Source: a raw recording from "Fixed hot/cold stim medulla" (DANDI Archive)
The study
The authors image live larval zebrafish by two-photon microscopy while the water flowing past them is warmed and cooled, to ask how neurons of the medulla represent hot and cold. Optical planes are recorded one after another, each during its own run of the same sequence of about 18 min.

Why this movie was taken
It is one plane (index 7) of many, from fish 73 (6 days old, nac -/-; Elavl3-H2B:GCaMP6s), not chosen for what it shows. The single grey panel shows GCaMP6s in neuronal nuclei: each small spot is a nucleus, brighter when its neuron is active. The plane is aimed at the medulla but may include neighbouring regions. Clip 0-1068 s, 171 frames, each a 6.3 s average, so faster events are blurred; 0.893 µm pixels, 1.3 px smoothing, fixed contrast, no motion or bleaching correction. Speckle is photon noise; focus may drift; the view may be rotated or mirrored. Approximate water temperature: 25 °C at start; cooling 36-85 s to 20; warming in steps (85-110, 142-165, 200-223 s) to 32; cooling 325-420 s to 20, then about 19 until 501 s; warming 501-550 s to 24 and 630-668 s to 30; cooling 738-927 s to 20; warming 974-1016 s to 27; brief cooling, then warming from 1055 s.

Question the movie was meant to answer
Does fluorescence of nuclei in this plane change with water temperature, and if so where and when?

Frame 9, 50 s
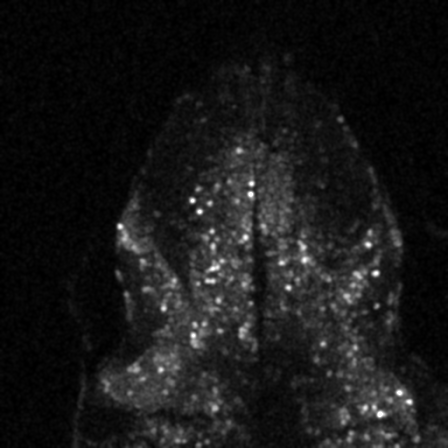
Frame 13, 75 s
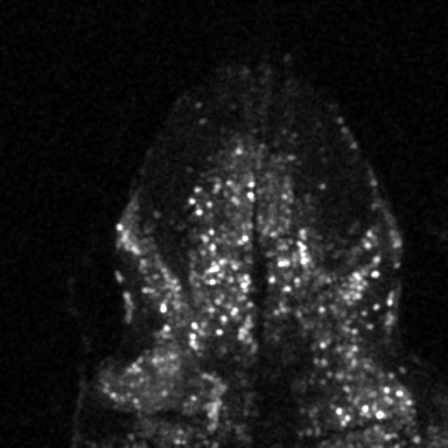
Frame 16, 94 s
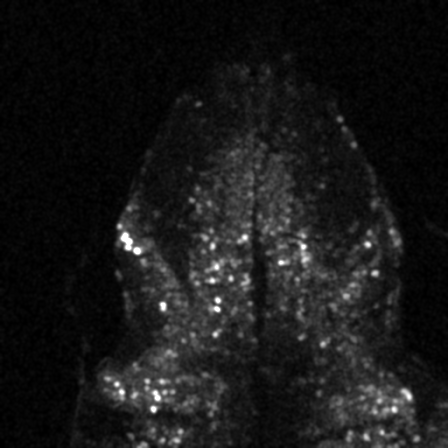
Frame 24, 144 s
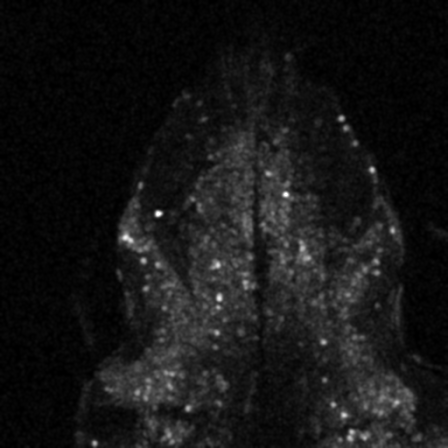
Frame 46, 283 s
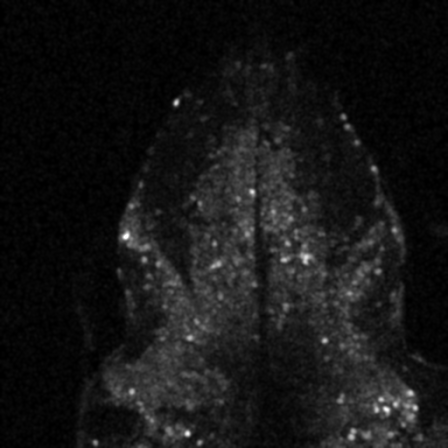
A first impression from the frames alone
The close paramedian pair is quiet while water cools and lights up when cooling stops, pauses or reverses. Seen: the pair is bright at 25 s, absent at 75 s, bright at 88-94 s after the first reversal, and bright at 427 s just after the second cooling ends. It is bright again at 823-854 s, weak at 880 s, hard to find at 905-924 s, and bright from 942 to 1005 s after the third cooling ends. Neighbouring planes had a temperature pause at about 815-875 s, which matches the 823-854 s activity if this plane had one too. The notes treated the pair as irregularly warming-linked. Inference: suppression by falling temperature with release or rebound explains more of its episodes, including the one in steady cold, and would make it a counterpart of the neurons active during cooling. It is not complete: the pair falls silent by 477 s, returns with warming at 509-515 s, and also flickers in the hot hold (302 s).

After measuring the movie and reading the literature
Two neurons brighten when cooling stops
In one plane of one larval zebrafish, two neighbouring neurons brightened at each of the four times that cooling from warmer water slowed or stopped, but why they did so, and whether other cells do it, is not settled.

Three tests came out against the wider claim, so I state them first. Cells elsewhere that seemed to behave alike mostly did not survive: 27 of 3,172 ROIs met a fixed rule, but 9 of 27 rose in the held-out pause and 3 of 27 exceeded what image state predicts. The pair dims at only 2 of 5 cooling onsets and rose at one. And its rise after the second stop is no larger than image state predicts (0.36, 0.36). I claim only the pair.

What is seen: two nuclei 8 µm apart, moving together (r=0.92), brighten as cooling slows or stops. The half-rise times are 88, 408, 817 and 936 s, against stops near 85, 420, 817 and 927 s (the log is approximate, and the pause comes from the neighbouring plane's log). Their gain (1.6-2.7-fold) was the largest of 42 neighbours at three stops and second at the pause. It is there without registration. A fifth cooling end, at 1055 s, in the hot focus state, gave almost nothing. Temperature alone cannot explain it: at 19-20 °C the pair is 0.17 at 470-503 s and 0.83 at 936-974 s.

Could the processing make it? The 6.3 s averaging blurs timing by about a frame but cannot create it. Fixed contrast clips the bright nuclei (32 and 25 frames), which understates peaks. No motion correction was applied; the picture slides up to 3 px with temperature and has hot and cold focus states. I therefore do not interpret silence in the heat. Focus indices are similar on either side of stops 1 and 3 while the pair doubles, so focus alone is unlikely, though without a volume it is not excluded. The clip omits only the last 11 of 2,576 raw frames.

What it means is inferred. An offset regressor raises R2 from 0.40 to 0.54 (0 of 155 shifts), but a warming-acceleration term gated to cool water reaches 0.50. The pair also fires at the start, on warming from 19 °C, and dips inside the pause. An upward bend in temperature, in cool water, is the simplest description; release or rebound from inhibition, and behavioural state, are untested.

The record has no paper. The nearest that I opened, MINE (PMC10310322), reports hindbrain neurons tuned to temperature acceleration under 22-30 °C waves. What is left as new is the cooler range and the tens-of-seconds response of one pair. Decisive tests: ramps halted at several temperatures and random times, volumetric motion correction, and tail recording.

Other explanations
1) Warming or acceleration cell gated to cool water rather than release from cooling: R2 0.50 against 0.54; not separable here; the reader's suppression-and-rebound account is one mechanism among these, about 20%. 2) Behaviour or internal state (swimming, arousal) shifting with temperature: no behaviour channel; fits the early activity, the 842 s dip, and the end-2 rise matched by image state; about 25%. 3) Temperature-linked focus change: image slides up to 3 px and has hot and cold focus states. Hot-period silence is not interpretable. For stops, focus index is similar across pairs (60-82 s 0.13, pair 0.43; 88-113 s 0.07, pair 0.81; 892-924 s 0.13, pair 0.30; 936-974 s 0.19, pair 0.83) and neighbours stay visible; about 15% as main cause; no volumetric data to exclude it. 4) Simple tuning to a cool band: rejected as sufficient, 0.17 and 0.83 at about 19-20 °C.

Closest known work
PMC10310322 (MINE, eLife 2023; opened at passages) is the nearest. Same: larval zebrafish, nuclear GCaMP6s; the Figure 7C caption assigns cluster 3 to the second derivative (acceleration) of temperature and the text places it almost exclusively in the hindbrain; cold-excited cells (cluster 12) in hind- and midbrain. An acceleration cell is expected to respond when cooling stops (inference). Differs: random waves of 22-30 °C, cluster 3 described as rate of heating over short timescales, no end-of-cooling response in the passages read. Figure not viewed. Left as new: at most the cool range (19-22 °C) and the activity lasting tens of seconds in one pair. PMC10624821 (Drosophila, 2023; opened at passages) mentions thermosensory projection neurons responding at onset or offset of a thermal transient; different animal and circuit. PMC4843090 (insect review; seen only as a search result) reports receptors excited by cooling and inhibited by warming.

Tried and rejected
Pair's trace as template in 5 other movies: no ROI above r=0.7. Adjacent planes gave no clear match for the pair. Random-event-time null had 95% levels of 60-153 cells, unusable; the observed 17-36 cells per movie were well below that level, so I used circular shifts. Circular shifts break the stimulus-locked focus change, hence the image-state control, which removed 24 of 27 cells; that control is harsh because image state also contains neural activity. Held-out pause: 9 of 27. Median pause change of rule cells was 0.12 (z7), 0.04, 0.02, -0.11, 0.19 (fish 88), 0.06. Correlation within cold-focus frames: warming rate 0.37, cooling rate -0.29.

